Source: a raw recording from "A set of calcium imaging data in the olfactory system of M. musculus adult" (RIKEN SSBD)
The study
In vivo two-photon GCaMP imaging of sensory neurons, their axon terminals in olfactory bulb glomeruli, and mitral/tufted cells, comparing activity during nasal airflow and during odors at several dilutions.

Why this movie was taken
It is one trial of an odor series, not chosen for what it shows, and may be uneventful. A tracheotomized mouse with GCaMP3 in mitral/tufted cells (dendrites in glomeruli, inferred) gets guaiacol 1:1000 (inferred from the label) for 12 s, with artificial sniffing, one cycle per 0.6 s (inferred). Onset at about 55 s is inferred, not recorded. Both panels show the same 489 x 24 µm strip, 0.66 µm per pixel. Top: fluorescence, gray, lightly smoothed. Bottom: dF/F against the mean of 48-53 s, 4 µm blur: black no change, red +30%, yellow +80%, white +150% or more, blue -25%, cyan -50%. 255 frames, 0.110 s apart, each the mean of 3 scans, cover 48.0 to 75.9 s of an 81 s recording. No motion or bleaching correction; detector offset not subtracted, so dF/F values are approximate.

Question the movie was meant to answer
Does fluorescence along the strip change during the odor period or with the sniff cycle, and if so where, when and in which direction?

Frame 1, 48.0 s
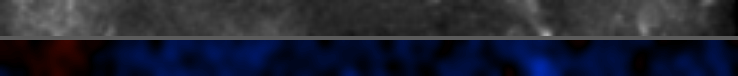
The strip probably crosses several glomeruli, the neuropil balls where sensory axons expressing one odorant receptor type contact the apical dendrites of mitral and tufted cells. Glutamate released by those axons depolarizes the dendrites, calcium enters through voltage-gated channels and NMDA receptors, and GCaMP3 brightens. Periglomerular and short-axon cells oppose this drive, so a glomerulus can be excited, unaffected or suppressed. Because the mouse breathes through a tracheal tube, its nasal airflow is set by the artificial sniff. In other work, airflow alone can drive some sensory neurons, partly through mechanosensitivity, so rhythmic activity may exist before any odor. Guaiacol should then test which glomeruli add a response, lose one or change their rhythm.

For now the mitral/tufted dendrites are at rest, about 7 s before the inferred odor onset. Resting GCaMP3 shows diffuse neuropil, densest at one end, and a few brighter thin processes or small profiles toward the other. Calcium signal in the dense end lies slightly above its pre-odor mean, while most of the remainder lies slightly below, most clearly beside one bright process. These small differences could reflect sniff phase, spontaneous activity, slight tissue movement or noise; a single frame cannot separate them.

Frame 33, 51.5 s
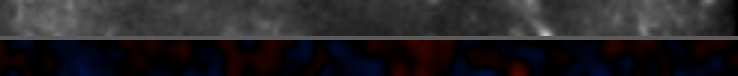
The mitral/tufted dendrites remain in their pre-odor state, but they are not silent: GCaMP3 rises and falls every 0.60 s, at the artificial sniff interval. The swing is about 6% either side of baseline in the neuropil next to the dense end and along the bright process, 3-4% in the dense end, and only about 2% in the dim middle neuropil. Airflow reaching mechanosensitive sensory neurons could pace this, and in other work such input accounts for much of the breathing-locked activity of the olfactory bulb (PMC8007577). Sideways tissue movement stays well below a micrometre and the swing follows neuropil borders, which favours activity; a small axial movement with each sniff cannot be excluded.

Two slower events ride on this rhythm. The dense neuropil loses its initial excess, dips about 10% near 49.3 s and recovers. The dim middle neuropil rises about 8% across roughly 70 µm from 50.6 to 51.4 s, then returns. Its size and its duration of more than one sniff suggest spontaneous input shared by one glomerulus's tufts rather than a sniff response, although low resting fluorescence makes it noisy.

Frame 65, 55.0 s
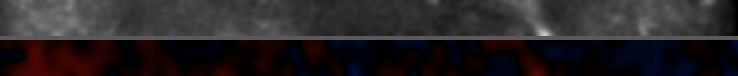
The mitral/tufted dendrites show no odor response up to the inferred onset; the sniff-paced rhythm continues, and the dense neuropil adds slower bouts of its own. The neuropil next to the dense end and the bright process keep swinging about 5-6% either side of baseline every 0.6 s. The dense neuropil rises about 12% near 52.0 s, is again 7-8% up between 53.2 and 53.8 s, falls to about -5% at 54.6 s and recovers by 55.0 s. These bouts span roughly 70 µm, a plausible size for one glomerulus, and begin before the odor, so its tufts probably share fluctuating spontaneous input. Similar bouts come at other times in repeat trials, which also argues for spontaneous activity.

The weak rise of nearly the whole strip at 53.7-53.8 s is one sniff crest coinciding with such a bout. The slight excess along the bright process near 55.0 s belongs to the same rhythm. Airflow-driven input is a likely pacemaker, with sniff-linked focus movement still possible.

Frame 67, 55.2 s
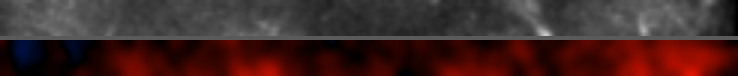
The mitral/tufted dendrites may be starting their first odor response: calcium signal rises across most of the strip within one 0.11 s frame, close to the inferred guaiacol onset. At 55.1 s the neuropil lies a few percent below baseline, in the usual trough of the sniff rhythm. By 55.2 s the neuropil beyond the bright process, roughly 100 µm across, is up about 15-20% and locally nearly 30%, and patches beside the dense neuropil reach about 20%. In the far neuropil this already exceeds the earlier sniff crests, which stayed below 10%. The dense neuropil does not join.

This unevenness fits odor-activated sensory axons exciting some glomerular tufts more than others. Such a fast rise would need near-synchronous input, as a single artificial inhalation could deliver. The bright process stays in place, which argues against a large lateral shift but not a small change in focus. One elevated frame cannot establish a response; persistence or repetition with the next sniff would help.

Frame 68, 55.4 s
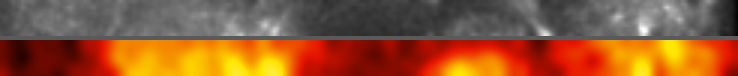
The mitral/tufted dendrites now show a strong excitatory response, very probably to the first guaiacol-laden sniff. Within about 0.2 s, GCaMP3 rises to roughly 55-65% above baseline on average, and locally to 80-95%, in three territories: about 120 µm beside the quiet dense end, about 70 µm before the bright process, and about 100 µm beyond it. Weaker zones separate them, as expected if several glomeruli receive strong odor-driven glutamate release while others receive little. The widest territory could contain more than one glomerulus.

The far territory was slightly higher at 55.2 s and the one beside the dense end is now level with it. All three climb together to within one 0.11 s frame, so one inhalation probably recruits them nearly synchronously; no difference in onset between these glomeruli is resolved.

Small bright profiles within the active neuropil also brighten, perhaps thick dendrites or tufted-cell bodies. The bright process stays in place, making movement an unlikely main cause. The dense end has risen by only about 14% and the dim neuropil by about 18%.

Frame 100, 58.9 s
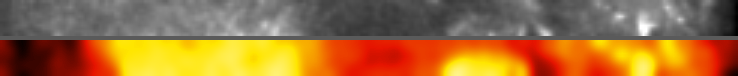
The mitral/tufted dendrites respond to each odor-laden sniff: GCaMP3 in the widest territory rises and falls every 0.6 s, on a raised level that peaks at the second and third sniffs and then declines. Its crests reach about 103, 134 and 138% above baseline at 55.5, 56.1 and 56.7 s, with troughs between them of about 70-85%. Each inhalation probably releases a pulse of sensory glutamate on calcium that has not yet cleared. The dome-shaped territory before the bright process and the far territory swing in step, by about 30% from trough to crest.

The territories then diverge. Averaged over a sniff, the widest falls only from about 113 to 97-104%, and the dome from about 100 to 86-92%, while the far territory falls from about 104 to 70% and its bright profile from about 137 to 100%. The bright process also responds, with crests near 50%, and fades. Adaptation of sensory neurons, presynaptic inhibition of their terminals or periglomerular inhibition could cause the uneven decline; in a related preparation, glomerular habituation was mainly peripheral (PMC4585128).

The dense end follows too, cresting near 50% at 56.1 s and averaging about 25% by 58.9 s. It peaks some 60 ms after its strong neighbour, so scattered light alone is unlikely. The dim zone settles at 40-48% with little sniff rhythm.

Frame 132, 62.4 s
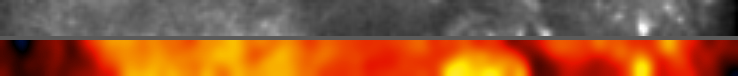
The mitral/tufted dendrites keep answering every sniff seven seconds after the inferred odor onset, while the strong territories adapt at different rates. The widest territory swings by about 50% between trough and crest, at steady 0.6 s intervals, and the dome follows it closely with about 33%. Their averages over a sniff decline slowly and together, from about 97 to 86-89% and from about 86 to 81%, so the dome does not clearly hold better than its wide neighbour. The far territory falls faster, from about 68 to 49%, and its brightest profile, perhaps a thick dendrite or tufted-cell body, from about 99 to 77%. The bright process falls from about 35 to 27%. Receptor adaptation or presynaptic inhibition of the sensory axons could differ between glomeruli; calcium alone cannot separate them.

The dim zone behaves differently: it stays near 40-50%, drifting slowly with little sniff modulation. In other work some glomeruli receive tonic odor-driven glutamate without respiratory patterning (PMC8059884), which could explain this and argues against scattered light from rhythmic neighbours. The dense end averages 20-25% with sniff crests of 30-35%, a weak but lasting excitation.

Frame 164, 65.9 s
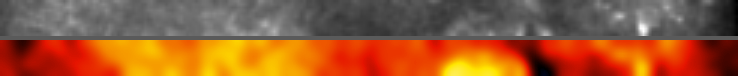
The mitral/tufted dendrites keep adapting slowly rather than settling to a plateau about 11 s after the inferred onset. Averaged over a sniff, calcium signal falls from about 87 to 79% above baseline in the widest territory, from about 81 to 72% in the dome, from about 49 to 41% in the far territory and from about 77 to 61% in its brightest profile. Each sniff still adds a pulse, about 45-50% from trough to crest in the widest territory, so sensory axons still release glutamate with every inhalation while the response weakens.

The dim zone makes its own slow excursion, to about 55% near 62.8 s and down to about 32% by 64.3 s, before recovering to 38%. It is high while the widest territory passes through ordinary troughs and crests, so this is independent, probably local input rather than a sniff response or scattered light.

The dense end strengthens again near the end, from about 20-25 to 30% per sniff, with a crest near 40% at 65.7 s, perhaps another spontaneous bout added to its odor drive. The flank of the bright process touches baseline only in the sniff troughs, so no inhibition is shown.

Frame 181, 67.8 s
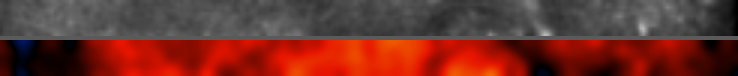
The mitral/tufted dendrites answer two more full odor sniffs, then a weaker one, and their strong response begins to end. GCaMP3 in the widest territory swings between about 55 and 100% above baseline, with crests at 66.2 and 66.9 s, one 0.6 s sniff apart. The dome and the far bright profile swing in step, so each inhalation probably delivers a pulse of sensory glutamate on top of residual calcium.

The third crest, at 67.3-67.4 s, is present but stunted, only about 63% after a trough of 51%. By 67.8 s the widest territory has dropped to about 23% and the dome to about 30%. This fits odor leaving the nose at about 67.3 s, 12 s after the response began. The fall from 60 to 23% within 0.33 s shows that calcium and GCaMP3 together can clear in a fraction of a second here, so the quick falls between sniffs need no movement to explain them.

The dim zone stays near 38-40%, now above its formerly brighter neighbour, so it has its own slower-decaying signal. The dense end falls from crests near 40% to about 4%, and a narrow part of it slips just below baseline, too little to call inhibition.

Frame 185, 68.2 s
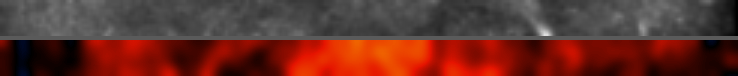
The mitral/tufted dendrites keep losing calcium as the odor response ends, at different rates in different glomerular territories. GCaMP3 in the widest territory falls from about 23% to 14% above baseline, and the dome from about 30% to 23%. Odor-driven glutamate release has probably stopped or weakened, leaving calcium clearance and indicator unbinding to set the decline.

A small sniff crest still interrupts it at 68.0-68.1 s, about 0.65 s after the stunted one: the widest territory and dome recover by about 3-4%, and the bright process rises from 4 to 17%. This is about the size of the pre-odor rhythm, so airflow alone, residual odor or sniff-linked movement could supply it, while the large pulses needed odor.

The dim zone does not decay over this half second, holding near 40% over roughly 90 µm, and is now the most active neuropil. Indicator kinetics alone should not spare it, since its neighbours cleared within about 0.3 s, so prolonged input or lasting dendritic depolarization is likelier. The dip on the flank of the bright process lifts with the sniff crest, so it is a trough of the rhythm rather than inhibition.

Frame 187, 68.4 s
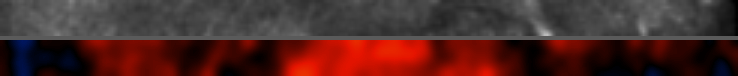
The mitral/tufted dendrites lose calcium nearly everywhere over these 0.2 s, as the falling phase of the sniff rhythm adds to the end of the odor response. The far territory's neuropil returns almost to baseline, from about 13 to 4%, the bright process falls from about 15 to 4%, the dome from about 23 to 16% and the widest territory from about 14 to 8%. The window covers less than half a sniff, so it shows a trough and cannot tell whether the next crest has been lost.

The dim zone falls as well, from about 40% to 28% above baseline. Its decay therefore looks delayed rather than absent, perhaps because input or dendritic depolarization outlasted that of its neighbours, although it has already shown slow swings of this size. It remains the most active neuropil, with its boundaries largely kept.

In the dense end a narrow strip lies about 5% below baseline. This is too small and brief to show inhibition after the odor.

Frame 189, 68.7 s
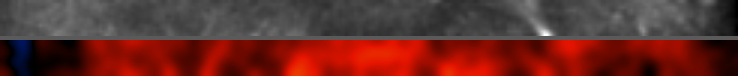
The mitral/tufted dendrites regain some calcium signal as the next sniff crest arrives: over roughly 0.2 s the far territory climbs from about 4 to 15% above baseline, the bright process from about 4 to 19%, the widest territory from 8 to 16% and the dome from 16 to 22%. The crest comes about 0.6 s after the small one at 68.0-68.1 s, so a sniff-paced rhythm outlasts the strong odor response.

A sniff carrying residual odor, or airflow alone, could release these small pulses of sensory glutamate; swings of similar size were present before the odor. The structures stay in place laterally, but a sniff-linked change of focus could add to the rise.

The dim zone does not follow the crest, staying near 25-30%, well below its 40% of half a second earlier. In the dense end, the narrow dip deepens to about -8% at 68.5 s and recedes by 68.7 s, which favours movement, noise or a sniff trough over lasting inhibition there.

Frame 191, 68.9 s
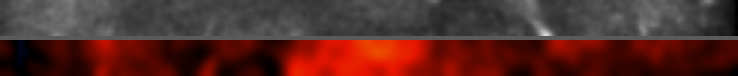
The dim zone's mitral/tufted dendrites stay active while the other odor-responding territories sink into the next sniff trough. Its GCaMP3 signal holds near 30-35% above baseline across roughly 95 µm, with sharp edges against both neighbours. This strengthens the case for a separate glomerulus, where lingering transmitter release or lasting dendritic depolarization probably keeps calcium entering after its neighbours' drive has dropped.

The far territory falls from about 15 to 9% within 0.2 s, the widest from about 16 to 8% and the dome from 22 to 13%. Falls in this proportion followed every odor sniff, so the speed does not count against a real calcium signal. The preceding rise therefore fits a small sniff-driven pulse, though focus movement could contribute.

The dense end rises by only about 5-10%, mainly where it meets the widest territory, and its narrow dip has gone. That dip gives little support for inhibition.

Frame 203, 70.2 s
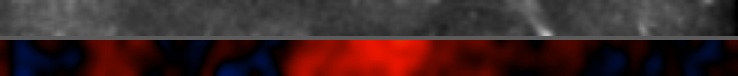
The dim zone's mitral/tufted dendrites outlast their neighbours: about 3 s after the inferred odor end, GCaMP3 there still lies roughly 25-40% above baseline. The strong territories cleared within a fraction of a second, so indicator decay cannot explain this; continuing input or dendritic depolarization is likelier. In other work, mitral/tufted dendrites in some glomeruli also stay active for seconds after an odor (PMC13066794). The dome falls to about 7-10%, and patches of the widest and far territories dip just below baseline at 70.2 s.

Calcium signal outside the dim zone rises with each sniff, at 69.2-69.3 s and again at 69.9-70.0 s, by about 8-10% in the far territory and 15-18% in the bright process. Airflow or residual odor could pace this; sniff-linked movement may add to it, most of all at the bright process. The dim zone swings by a similar amount, but more slowly and irregularly.

A narrow outer part of the dense end stays about 3-8% below baseline for most of this second, while its inner margin remains 10-20% raised. Weak local inhibition after the odor is possible, but so is slow focus drift.

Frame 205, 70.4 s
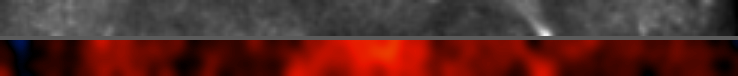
The mitral/tufted dendrites outside the dim zone gain calcium signal within 0.2 s, as the next upswing of the post-odor sniff rhythm. GCaMP3 in the widest and far territories climbs from about baseline to roughly 10% above it. The rise starts at 70.3 s and reaches 70.4 s about half a second after the last crest, as a 0.6 s cycle predicts.

Its breadth fits airflow or residual odor reaching many glomeruli weakly, with tissue movement as a possible contributor. The bright process rises most, from about 4 to 18% on average and to about 25% along its brightest part. It sits on steep brightness borders, so a small focus shift would affect it strongly, although calcium entry into that process would also brighten it.

The dim zone changes little, from about 27 to 31% in its core, so its lasting activity continues largely apart from this rhythm. The dense end's narrow outer dip fades to near baseline, which weakens sustained inhibition as its cause.

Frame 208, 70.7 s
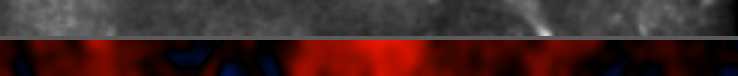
The sniff-paced upswing passes and the mitral/tufted dendrites outside the dim zone sink back. The far territory and bright process crest at 70.5 s, at about 14 and 24% above baseline, while the widest territory is already level at 70.4 s and leads them slightly. By 70.7 s the widest and far territories average only 2-3% above baseline, with parts below it.

With earlier rises at about 68.7, 69.3 and 69.9 s, this crest supports a rhythm close to the sniff interval. Weak airflow- or residual-odor-driven input could pace it. The slight lead of one territory over another fits separate neural inputs better than one rigid movement of the tissue, though focus movement may still add to it.

The dim zone eases over the same 0.3 s to about 22-25%, its lowest since the odor, with sharp edges. It also moved without the rhythm earlier, so this dip need not be sniff-driven. The patchy dips elsewhere are too brief to call inhibition.

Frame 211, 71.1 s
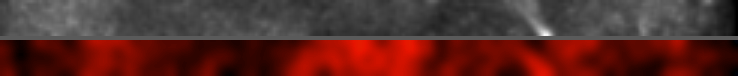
The mitral/tufted dendrites outside the dim zone enter another sniff-paced upswing, about 0.6 s after the crest at 70.4-70.5 s, which strengthens the case for a post-odor rhythm. GCaMP3 in the widest and far territories averages about 2% above baseline at 70.8 s, with patches below it, then rises to about 9 and 12% by 71.1 s. Airflow or residual odor could drive such a weak pulse. The bright process again gains most, from about 5 to 19%, so sniff-linked movement remains a possible contributor there.

The dim zone does not share this timing. It stays near 23-28% through its neighbours' trough and crest, with only a slight, brief rise at 70.8 s. Its lasting activity is therefore sustained, or varies for local reasons, rather than being rebuilt by each sniff.

The dense end's outer dip lifts to slightly above baseline by 71.1 s, again arguing against sustained inhibition.

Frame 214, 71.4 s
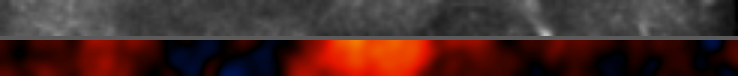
The dim zone's mitral/tufted dendrites gain calcium while the neuropil on both sides passes into a sniff trough. Its GCaMP3 signal climbs from about 26% above baseline at 71.1 s to about 40-45% in the core by 71.4 s. Over the same 0.3 s the widest territory falls from about 9 to 1%, with patches just below baseline, the far territory from about 12 to 3%, and the bright process from about 19 to 4%.

Opposite changes fit one uniform focus shift poorly, so the dim zone's rise is probably real. One opposed half-cycle does not show that it alternates with its neighbours: only a much smaller rise came in the previous trough, and its slow swings have not kept to the sniff interval. Irregular local network activity or spontaneous transmitter release onto its tufts fits better than delayed sniff input.

The widest territory's patchy dips come at the usual trough of the rhythm, so they do not show lateral inhibition.

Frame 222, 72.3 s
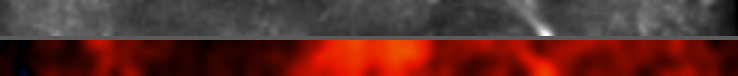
The mitral/tufted dendrites keep their sniff-paced fluctuation after the odor, while the dim zone stays active about 5 s beyond the inferred odor end. The bright process crests at 71.7 s and again at 72.3 s, at about 22-26% above baseline on average and 30-37% along its brightest part. With the crests at 70.5 and 71.1 s this makes four at nearly 0.6 s intervals, and the widest and far territories swing with it, so sniff pacing is well supported. Airflow or residual odor is the likely pacemaker; the process fades to about 7-9% between crests, no faster in proportion than after odor sniffs, so its speed does not point to movement, although a small focus change remains possible.

The dense end joins at 71.7 s, at about 17%, but hardly at 72.3 s, so that rise was probably a spontaneous bout like those before the odor.

The dim zone eases from about 41 to 33% by 71.8 s, regains about 42% at 72.1 s and slips to 37% at 72.3 s. These turns match neither its neighbours' crests nor their troughs consistently. Lasting depolarization or transmitter release still best explains its sustained signal.

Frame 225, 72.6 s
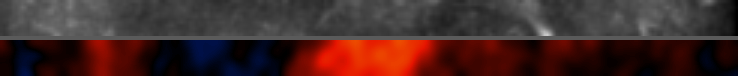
The mitral/tufted dendrites outside the dim zone enter another trough of the post-odor sniff rhythm. The bright process drops from roughly 26% to 7% above baseline over 0.3 s without changing place, and the far territory fades from about 15 to 4%. The widest territory sinks from about 6% to just under baseline on average, with patches at about -6%, much as it did at 71.4 s. Repeated dips at this phase are the troughs of a rhythm around a signal that has returned to its resting level, so they need no added suppression.

The dim zone's core slips from about 37 to 28% at 72.5 s, then returns to 37% as its neighbours reach their trough. It moved down with them first and up against them afterwards, so local network activity fits better than delayed sniff input. Its sharp edges remain, so a separate glomerulus with lasting depolarization is still likeliest.

The dense end's inner margin holds near 12-16% while the far territory falls, so this strip keeps a weak after-response that hardly follows the rhythm.

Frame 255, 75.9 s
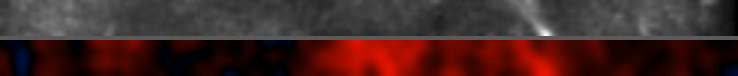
The dim zone's mitral/tufted dendrites remain active to the end, about 8.6 s after the inferred odor end. Their GCaMP3 signal swings slowly between about 21 and 48% above baseline, high at 72.9 and 74.5 s and low at 73.5 and 75.7 s. The final 23% lies within these swings, so waning is not established. The zone has instead become narrower: its border with the widest territory, kept sharp on the dome side, has drawn back by roughly 25-30 µm since the odor ended. Perhaps the strip near that border belongs to dendrites whose drive decays over seconds, while a core about 70 µm across keeps a lasting depolarization or transmitter release.

The bright process does not climb steadily. It keeps pulsing with each sniff, at 72.8, 73.5, 74.1, 74.7, 75.35 and 75.9 s, from troughs of 3-8% to crests of about 17-23%, so no new activation is seen. The far territory and the dome pulse weakly with it.

The widest territory now swings about its pre-odor level, from about +2 to +4 at crests to -4% at troughs. Such small dips reflect the rhythm, or slight drift of the baseline, and do not show suppression.

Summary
Odor-driven sensory axons release glutamate onto mitral/tufted dendrites within glomeruli, and the resulting calcium entry brightens GCaMP3; local inhibition and receptor adaptation can limit it. From 48 to 55 s these dendrites already fluctuated by a few percent every 0.60 s, the artificial sniff interval, with slower spontaneous bouts in the dense end and the dim zone. At 55.2-55.4 s, close to the inferred guaiacol onset, three glomerulus-like territories were excited together within about 0.2 s. Crests reached 115-138% above baseline at the second and third sniffs (56.1-56.7 s). Every later odor sniff added a pulse, about 50% from trough to crest in the widest territory. The widest and dome-shaped territories adapted slowly, losing about a quarter, while the far territory lost about half. The dense end was weakly excited throughout, averaging 20-35%, and the dim zone held 35-55% with little sniff rhythm. After a stunted crest at 67.3-67.4 s the strong territories collapsed within about half a second. The dim zone stayed roughly 20-48% above baseline to the end while other regions returned to a weak sniff-paced rhythm.

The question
The movie answers it for this trial, and three repeat trials agree. During the odor, calcium signal rises everywhere along the strip: strongly in three territories, moderately in the dim zone and bright process, and weakly in the dense end (55.2-67.4 s). No region is convincingly suppressed. Odor times are inferred, but the size, speed, borders and repetition make drift or movement an unlikely main cause.

Fluorescence also follows the sniff cycle, at about 0.60 s, before, during and after the odor. In the widest territory the swing is about 6% either side of baseline before, 25% during and 4% after. No sniff trace confirms the phase. Sideways movement is well below a micrometre; a small axial movement could contribute to the weak rhythm outside the odor period. The dim zone is the exception, carrying almost no sniff rhythm.

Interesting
1. The dim zone's activity outlasts its stronger neighbours by over 8 s (68.4, 70.7 and 75.9 s), in slow irregular swings, while its border toward the widest territory retreats by 25-30 µm. Persistence and narrowing recur in all three repeat trials, although persistence is weaker in one. Its glomerulus may receive tonic, prolonged transmitter release or hold a lasting dendritic depolarization. I am confident of the persistence, not of its cause. Imaging glutamate and dendritic calcium together would separate these.

2. Neighbouring territories adapt differently under the same odor: between 56-58 and 64-67 s the widest and the dome each lose about a quarter, while the far territory and the bright process lose about half, in this trial and similarly in the repeats. Receptor adaptation or presynaptic inhibition could differ between glomeruli. I am confident of the difference; blocking GABA-B receptors while imaging axon terminals would test presynaptic inhibition.

3. Odor seems to change the timing of the rhythm, not only its size. Relative to the bright process, the widest territory crests about 40 ms later before odor, about 15 ms earlier during it and about 35 ms earlier after it, and all three repeats shift in the same direction. One rigid tissue movement would not readily shift one territory against another, so odor and airflow inputs may combine at different phases in different glomeruli. My confidence is moderate, because the shift is smaller than one frame and estimated from many cycles; a recorded sniff trace, with airflow alone and a calcium-insensitive second fluorophore, would test it.

